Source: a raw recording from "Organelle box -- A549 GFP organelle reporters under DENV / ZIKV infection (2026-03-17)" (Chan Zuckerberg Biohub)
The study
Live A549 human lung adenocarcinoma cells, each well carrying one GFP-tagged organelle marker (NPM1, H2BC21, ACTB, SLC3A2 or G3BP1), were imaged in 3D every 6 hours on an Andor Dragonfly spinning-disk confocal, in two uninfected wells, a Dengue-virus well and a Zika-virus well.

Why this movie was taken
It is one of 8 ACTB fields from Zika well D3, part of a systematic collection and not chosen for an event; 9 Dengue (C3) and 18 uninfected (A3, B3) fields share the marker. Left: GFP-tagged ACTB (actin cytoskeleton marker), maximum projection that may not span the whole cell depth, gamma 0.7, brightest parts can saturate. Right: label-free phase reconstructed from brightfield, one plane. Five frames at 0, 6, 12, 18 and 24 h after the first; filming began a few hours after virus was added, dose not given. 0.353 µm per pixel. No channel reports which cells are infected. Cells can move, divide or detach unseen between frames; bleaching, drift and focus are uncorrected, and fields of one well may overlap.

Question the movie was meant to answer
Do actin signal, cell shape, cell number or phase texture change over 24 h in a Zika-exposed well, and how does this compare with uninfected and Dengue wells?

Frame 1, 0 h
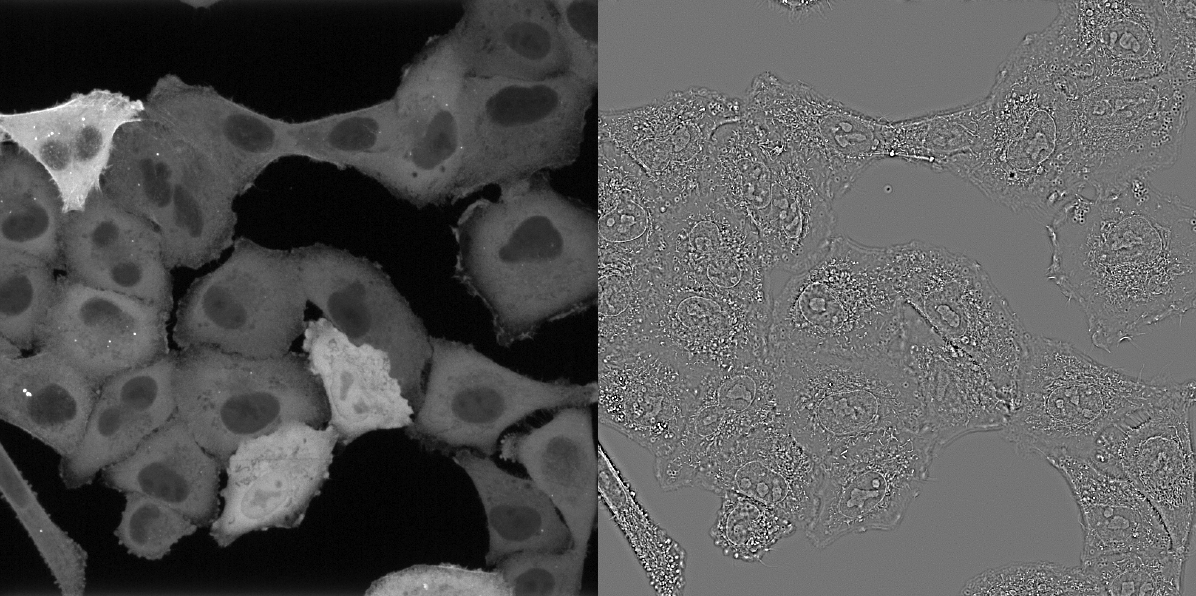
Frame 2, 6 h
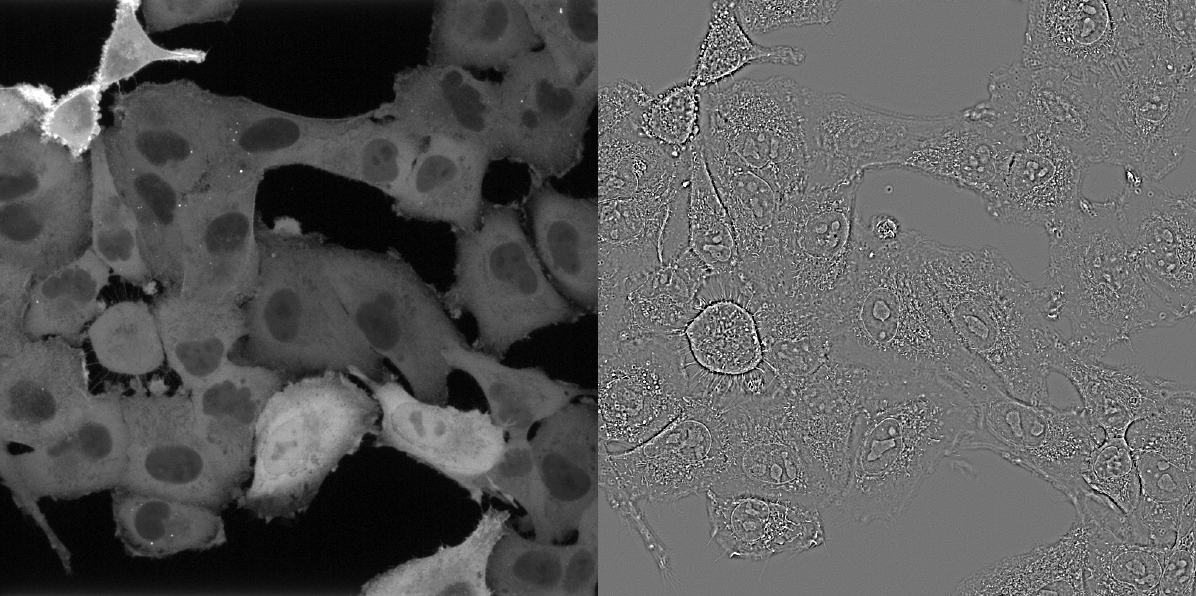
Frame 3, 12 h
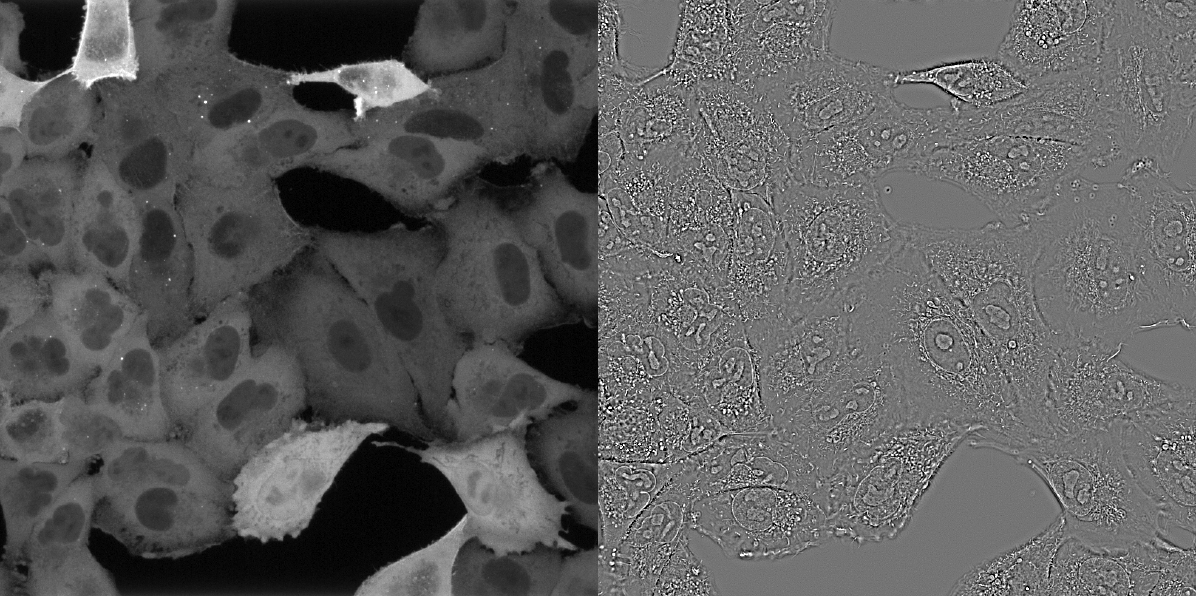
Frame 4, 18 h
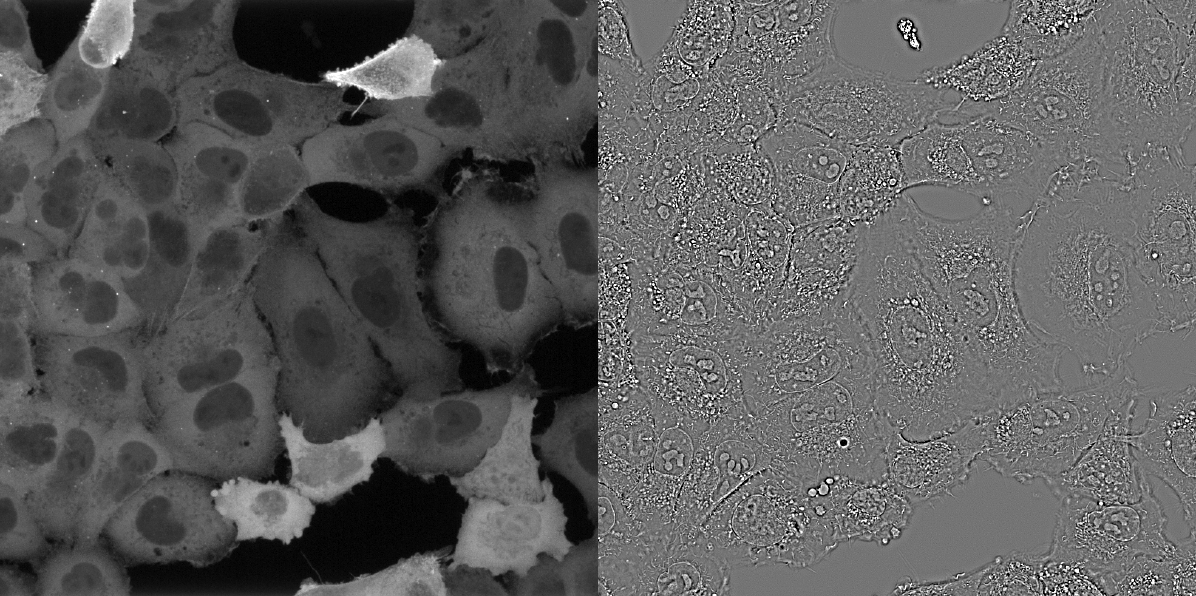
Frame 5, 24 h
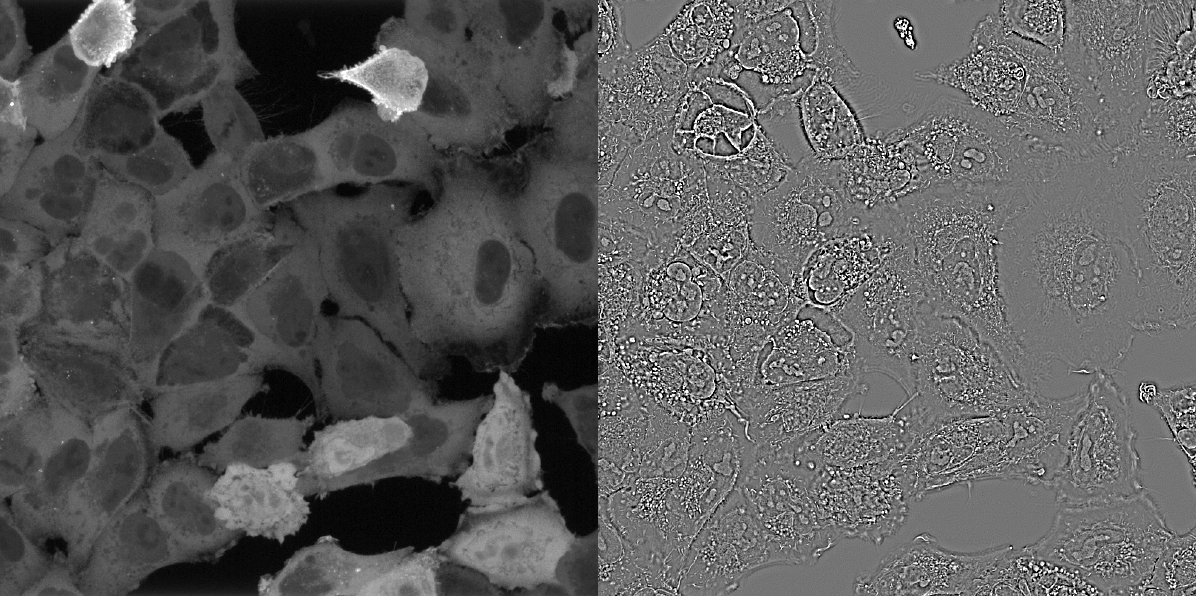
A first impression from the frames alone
Smooth, ACTB-poor compartments wrap nucleus-like cores, possibly from a dilated perinuclear or ER space. Seen: at 24 h several left-hand cells contain or border sharp-rimmed, organelle-free spaces in phase. Some are crescents, and one set is divided by thin septa around a granular core. ACTB is reduced over them but not absent. Known: Zika replicates on ER membranes, which are continuous with the outer nuclear envelope, and the notes cite ER vacuolation in other cells. Inference: the crescent and spoke-like arrangement around a core would fit swelling of the perinuclear cisterna or nearby ER, with septa as the remaining cytoplasm. Scattered lysosomal vacuoles fit less well. Cell-in-cell structures, folded overlapping cells or gaps between cells remain possible. The notes report similar spaces in a Dengue field, so they are not Zika-specific.

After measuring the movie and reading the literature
Giant clear spaces around nuclei in virus wells
In the last frame of a day-long movie, at least four cells in a Zika-exposed field had or bordered large clear spaces, sometimes split by thin walls; similar spaces appeared in the one other Zika field and the one Dengue field opened but were not seen in three uninfected fields, and they resemble the giant vacuoles already known from Zika-infected cells.

What could not be tested comes first. No ER, nuclear-envelope, lysosome, membrane or virus marker was imaged, the z-stack is not available, there is one well per virus, and scoring was not blind. The source of the spaces, and whether virus caused them in any given cell, is therefore inference.

What is seen: at 24 h at least four cells on the left of this Zika-well field contain or border large, smooth, sharply outlined spaces. The clearest has a granular core surrounded by pockets with thin walls between them. I could not identify a nucleus in that core; in two other cells one is visible. Actin signal in most pockets is low, 0.03-0.08 against 0.23 in a neighbour's cytoplasm and almost zero outside cells, but two spots near edges read about 0.12, similar to or above the cores. The area looked ordinary at 18 h.

Similar spaces appear in the other Zika field and the Dengue field opened, and not by eye in three uninfected fields from two wells. A detector found 10, 7 and 7 regions in the three virus-well fields at 24 h, against 0, 0 and 1. Single hits are noise, the detector was tuned after most fields had been seen, and loose settings do not separate the conditions. Smaller dark vacuoles in the Dengue field may be a different kind.

One cell in the second Zika field is the most informative. At 18 h it borders background and has one nucleus with bright actin dots. At 24 h what appears to be the same cell has a clear moat, with nucleus, granules and dots inside and an actin-richer rim outside. For this one cell that argues against a swallowed cell, a gap between cells, and swelling of the space between the nuclear membranes alone. Published drug-induced swelling of that space reached about 0.12 µm; this moat is micrometres wide. Another cell has separate pockets around a granular core, which is compatible with merging, but merging was not seen.

The projection cannot make the phase outlines. It can add actin signal to a pocket, lay a neighbour's rim over it, and hide whether the moat is closed in depth.

The best explanation is giant intracellular vacuoles (about 80%), mainly from dilated ER (about 60%). The nearest paper opened, a review, describes ER-derived vacuoles and paraptosis-like death in Zika infection; the primary 2017 paper could not be opened. The phenomenon is known. What may be new is only the moat geometry in A549, complete in one cell. The record itself has no paper. ER-lumen and lamin markers imaged every 10 minutes from 18 to 24 h would decide.

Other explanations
1. Swelling of the nuclear-envelope cisterna itself, as main origin (about 8%). For: moat touches the nucleus on one side in ZIKV_6. Against: granular cytoplasm and ACTB dots share the core (1 clear cell); moat width about 5-9 µm by eye, against up to about 0.12 µm in drug-stressed cells (PMC10264389; drug, not virus). Continuity with swollen ER is not excluded.
2. Endolysosomal, macropinocytic or giant unilocular vacuoles (about 12%, within the intracellular total). For: equally large and clear. Against: the published giant unilocular vacuole needs actin disruption and matrix detachment (PMC11542918); no marker here decides.
3. Gaps beside retracted or folded cells (about 15%, higher for individual main-movie crescents). For: rims can belong to neighbours; GFP-dark cells exist. Against: the ZIKV_6 moat cell borders open background; septa; ACTB above background, though projection can add that.
4. Cell-in-cell (about 4%). Against: one visible nucleus in the moat cell, dots persist; tested in one cell only, and a GFP-dark cell could be missed.
5. Focus or reconstruction artefact (under 2%): dark areas in GFP match phase spaces at the clearest cells.
6. Well effect unrelated to virus: cannot be excluded with one well per virus.

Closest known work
NEAREST OPENED: PMC6971992 (review; passages read): ER-derived cytoplasmic vacuoles in Zika-infected cells by time-lapse and electron microscopy, ending in paraptosis-like death. Same: large clear vacuoles. Differs: the passages do not describe A549 or a moat isolating nucleus plus organelles.
- Monel et al. 2017 EMBO J (PMC5470047): the primary source; tried, not in the open collection. HeLa, fibroblasts and astrocytes according to PMC9555206. Its figures could show the same geometry.
- PMC9555206 (passages): neural progenitors, 217 of 247 infected cells vacuole-positive.
- PMC7508361 (passages): vacuolation and ER changes in infected myoblasts at 48 h.
- PMC8265652 (passages): Zika stress response in A549; word search for vacuoles found nothing.
- PMC13288479 (passages): A549; microtubule cage around nucleus and viral vesicles. Passages found do not describe a clear moat.
- PMC10264389 (passages): nuclear-envelope swelling, nanometre scale.
- PMC11542918 (passages): giant unilocular vacuoles.
- PMC8121593, PMC6249643 (not opened, abstract openings only): vacuoles in dengue-exposed monocytes; label-free imaging of other viruses.
LEFT AS NEW: at most the moat geometry in A549, complete in 1 cell.

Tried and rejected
- Looser detector thresholds did not separate vacuoles from ordinary smooth cytoplasm; at the loosest, one uninfected field exceeded both Zika fields in area. Area totals are rough and parts of visible moats are missed.
- Two hand-placed ZIKV_6 'moat' spots read 0.175 (bottom) and 0.116 (top), with phase SD 47 and 46; I judged that they hit edges and did not use them, but taken at face value they go against a uniform ACTB-poor moat.
- A check returned no output and was repeated as a check.
- Nuclear-envelope swelling alone was judged unlikely because granules share the core.
- No blind scoring, no cell denominator, no significance test: wells are the independent units.

